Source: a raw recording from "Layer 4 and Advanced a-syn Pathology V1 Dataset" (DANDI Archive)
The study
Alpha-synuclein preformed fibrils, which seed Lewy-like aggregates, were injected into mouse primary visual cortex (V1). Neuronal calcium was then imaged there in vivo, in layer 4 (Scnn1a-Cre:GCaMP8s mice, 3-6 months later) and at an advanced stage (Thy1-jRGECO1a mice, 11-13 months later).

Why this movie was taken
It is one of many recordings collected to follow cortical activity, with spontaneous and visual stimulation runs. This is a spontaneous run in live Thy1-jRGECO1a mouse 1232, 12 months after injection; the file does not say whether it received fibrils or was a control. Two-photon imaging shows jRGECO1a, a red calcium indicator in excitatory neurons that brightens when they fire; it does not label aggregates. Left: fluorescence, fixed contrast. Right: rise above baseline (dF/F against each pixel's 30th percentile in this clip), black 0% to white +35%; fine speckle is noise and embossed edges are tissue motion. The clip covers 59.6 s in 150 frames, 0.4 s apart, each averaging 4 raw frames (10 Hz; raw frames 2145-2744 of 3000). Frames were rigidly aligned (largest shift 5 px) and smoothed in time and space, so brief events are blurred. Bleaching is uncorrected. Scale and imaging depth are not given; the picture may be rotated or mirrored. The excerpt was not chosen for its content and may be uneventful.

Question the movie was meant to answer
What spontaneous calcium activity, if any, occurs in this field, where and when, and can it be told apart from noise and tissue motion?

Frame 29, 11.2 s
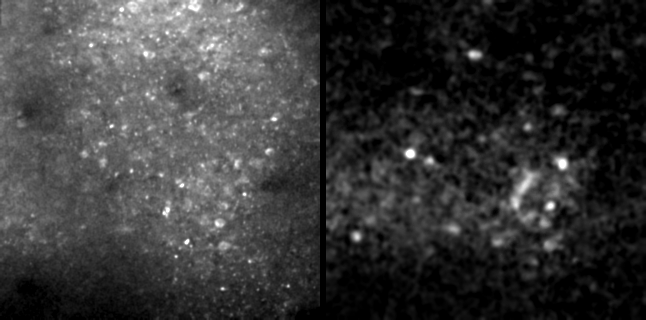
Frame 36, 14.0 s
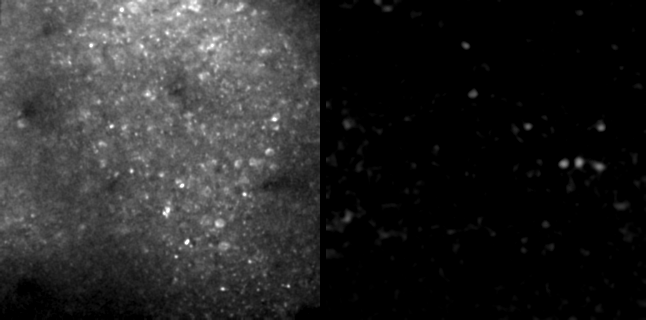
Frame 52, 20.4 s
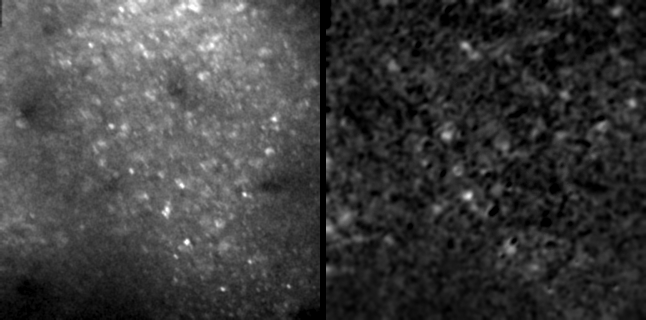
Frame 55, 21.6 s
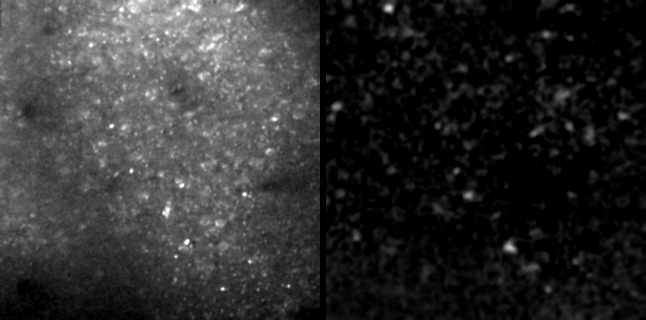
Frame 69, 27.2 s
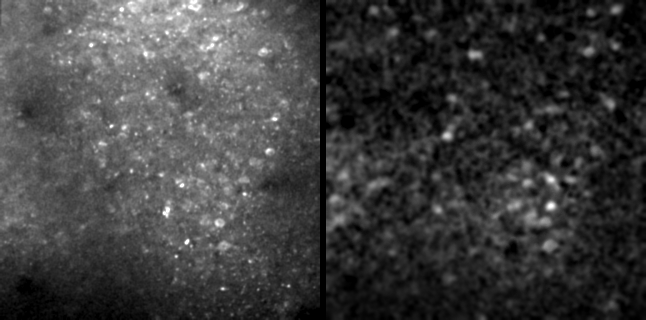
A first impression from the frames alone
The 11.2 s bout and the 27.2-28.8 s bout look like the same broad event, a second bout type. Seen: both have a horizontally extended neuropil haze in the lower half with a quiet upper field, a bright compact cell at the same place within the vessel-side group (11.2, 11.6, 27.2 s; also bright at 15.2 s), and an upper-field spot at the same place (11.2, 11.6, 27.2 s). A distant cell lit at 11.2-11.6 s appears to light at the same place at 28.8 s. The notes call these bouts the second and fourth and do not link them. They differ from the compact oblique chain of about 6, 35 and 47 s, which mostly uses other cells. Inference: the neighbourhood may have at least two recurring activity modes, one broad and neuropil-rich and one compact and soma-dominated, perhaps from different input sources.

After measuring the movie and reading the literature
Two bursts share three spots, not a type
Two short bursts of spontaneous activity in one mouse's visual cortex, 16 seconds apart, lit three of the same spots and a patch of background glow, but this partial overlap does not establish a separate kind of event.

The reader linked bouts of spontaneous activity at 11.2 s and 27.2-28.8 s as one broad event type, distinct from a compact oblique chain. The tests that typing needs came out against it or could not be run. Sixteen bouts show no cluster structure (silhouette at most 0.15). Haze relative to cells does not sort them: 0.41 and 0.27 for the supposed broad bouts, 0.05 by 28-28.8 s, and 0.32 and 0.48 for two chain bouts. Half-run validation was not run, and the full recording was not available.

What is seen. All three named spots light in both bouts, well above noise. They peak together in the first bout, but the distant one lags by 1.6 s in the second. The vessel spot also fires alone at 15.2 s. Haze across the lower half is the clip's strongest at 11.2 s and fifth-ranked at 27.2 s. The upper field is quiet only in the first bout: one active upper cell, against three to eight later. Of 107 automatic ROIs, 6 and 18 were active and 3 shared; 2-3 were shared at each of six detection thresholds, below chance p 0.05 in one. These sets miss the vessel spot, so overlap is slightly underestimated.

Against my own reading, the resemblance is not random. The pair ranks 1-4 of 114 at all six thresholds and at the 96th-99th percentile of active frame pairs, so the reader's refutation criterion is not met. Corrected for choosing the best pair, it is borderline: p 0.043 in one set, 0.061-0.147 in six others. The haze map also matches between these bouts after row averages are removed, but not at 34 s. Chain bouts resemble one another no better, so the chain is not secure either.

Could processing do it? Averaging 0.4 s and 1-2-1 smoothing blur order and duration; the 60 s excerpt leaves only two examples; each pixel's percentile baseline is clip-specific. The haze is strongly row-structured, and static structure brightened with it, as gain change would give, though that test is within noise. Its decay over a second and sideways differences favour neuropil calcium, an inference. Shared spots show no sign of motion.

Elsewhere. The cell group could not be located in 2 of 2 same-mouse movies. Bout pairs beyond chance occurred in 2 of 4 other movies, one under gratings.

In print, recurring V1 ensembles (PMC8376248) and coherent neuropil (PMC5519560) cover this; only this particular pair is new. No source paper was found. Input source is untested, and with treatment unknown nothing here bears on synuclein.

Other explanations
1. A genuine recurring activity mode. About 15%. For: 3 shared spots, top-ranked pair similarity, shared row-removed haze. Against: 2 occurrences in 60 s, borderline after correction, no clusters, different upper-field activity. The three spots, chosen after the fact, had two or more joint events in 9% of circular shifts.

2. The haze is a gain, focus or scan artefact. About 12%, for the haze only. For: row share 0.68 against column share 0.08 at frames 28-30; 11 frames with row share above 0.6 and none with column share above 0.6; static image structure in the band brightened together with the haze (both about 5% at frames 29 and 69), as a gain change would give. That test cannot decide: residual sd is 3-4%. Against: rise and decay over more than 1 s, sideways differences between bouts, unchanged sharpness-to-brightness ratio, which gives no sign of defocus. An additive light leak is unlikely because the change grows with baseline.

3. Motion making the shared spots. About 3%. Against: no shift above 0.4 px; r with decorrelation -0.03 to 0.17; no sharpness change in the band at frames 28-30 or 69-73. Small local axial movement is not fully excluded.

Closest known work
Nearest: PMC8376248 (opened, passages). Same: recurring, partly overlapping coactive groups in mouse V1 spontaneous activity, found by frame similarity. Differs: GCaMP6, 5-min runs, significance-filtered ensembles, no synuclein. Left as new: only this pair in this field, and no established event type.

PMC5519560 (opened, passages). Same: V1 neuropil modulations coherent over at least 200 um and stronger in correlation than cells. Differs: OGB/GCaMP6s, gratings.

PMC8643497 (opened, passages). Same: fibril model, cortical two-photon imaging. It reports raised activity, and raised pairwise correlation during whisking but not in stationary epochs. Differs: striatal injection, S1, GCaMP6s, no bout types; the present mouse's injection is unknown.

PMC8389421 (not opened; abstract opening): multiple states of ongoing activity in rat visual cortex by electrocorticogram.

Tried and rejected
Additive light leak; single-frame scan flash; in-plane motion. Bout clusters. Neuropil-to-soma ratio as separator. Field matching by translation to the mouse's other two movies. Structure-versus-brightness test of gain against neuropil: undecided. The first automatic repeat test crashed and was rerun with the edge rule fixed and the bout threshold lowered from 4 to 3 cells. Half-run train/test clustering was not done: too few bouts per half. Corrections to my first draft: the vessel spot lacks a centred ROI, checked in a check, so the drop-one result for it in a check (0.34) removed a neighbour; and dropping 'all three' (0.22) left the true vessel spot unsampled.

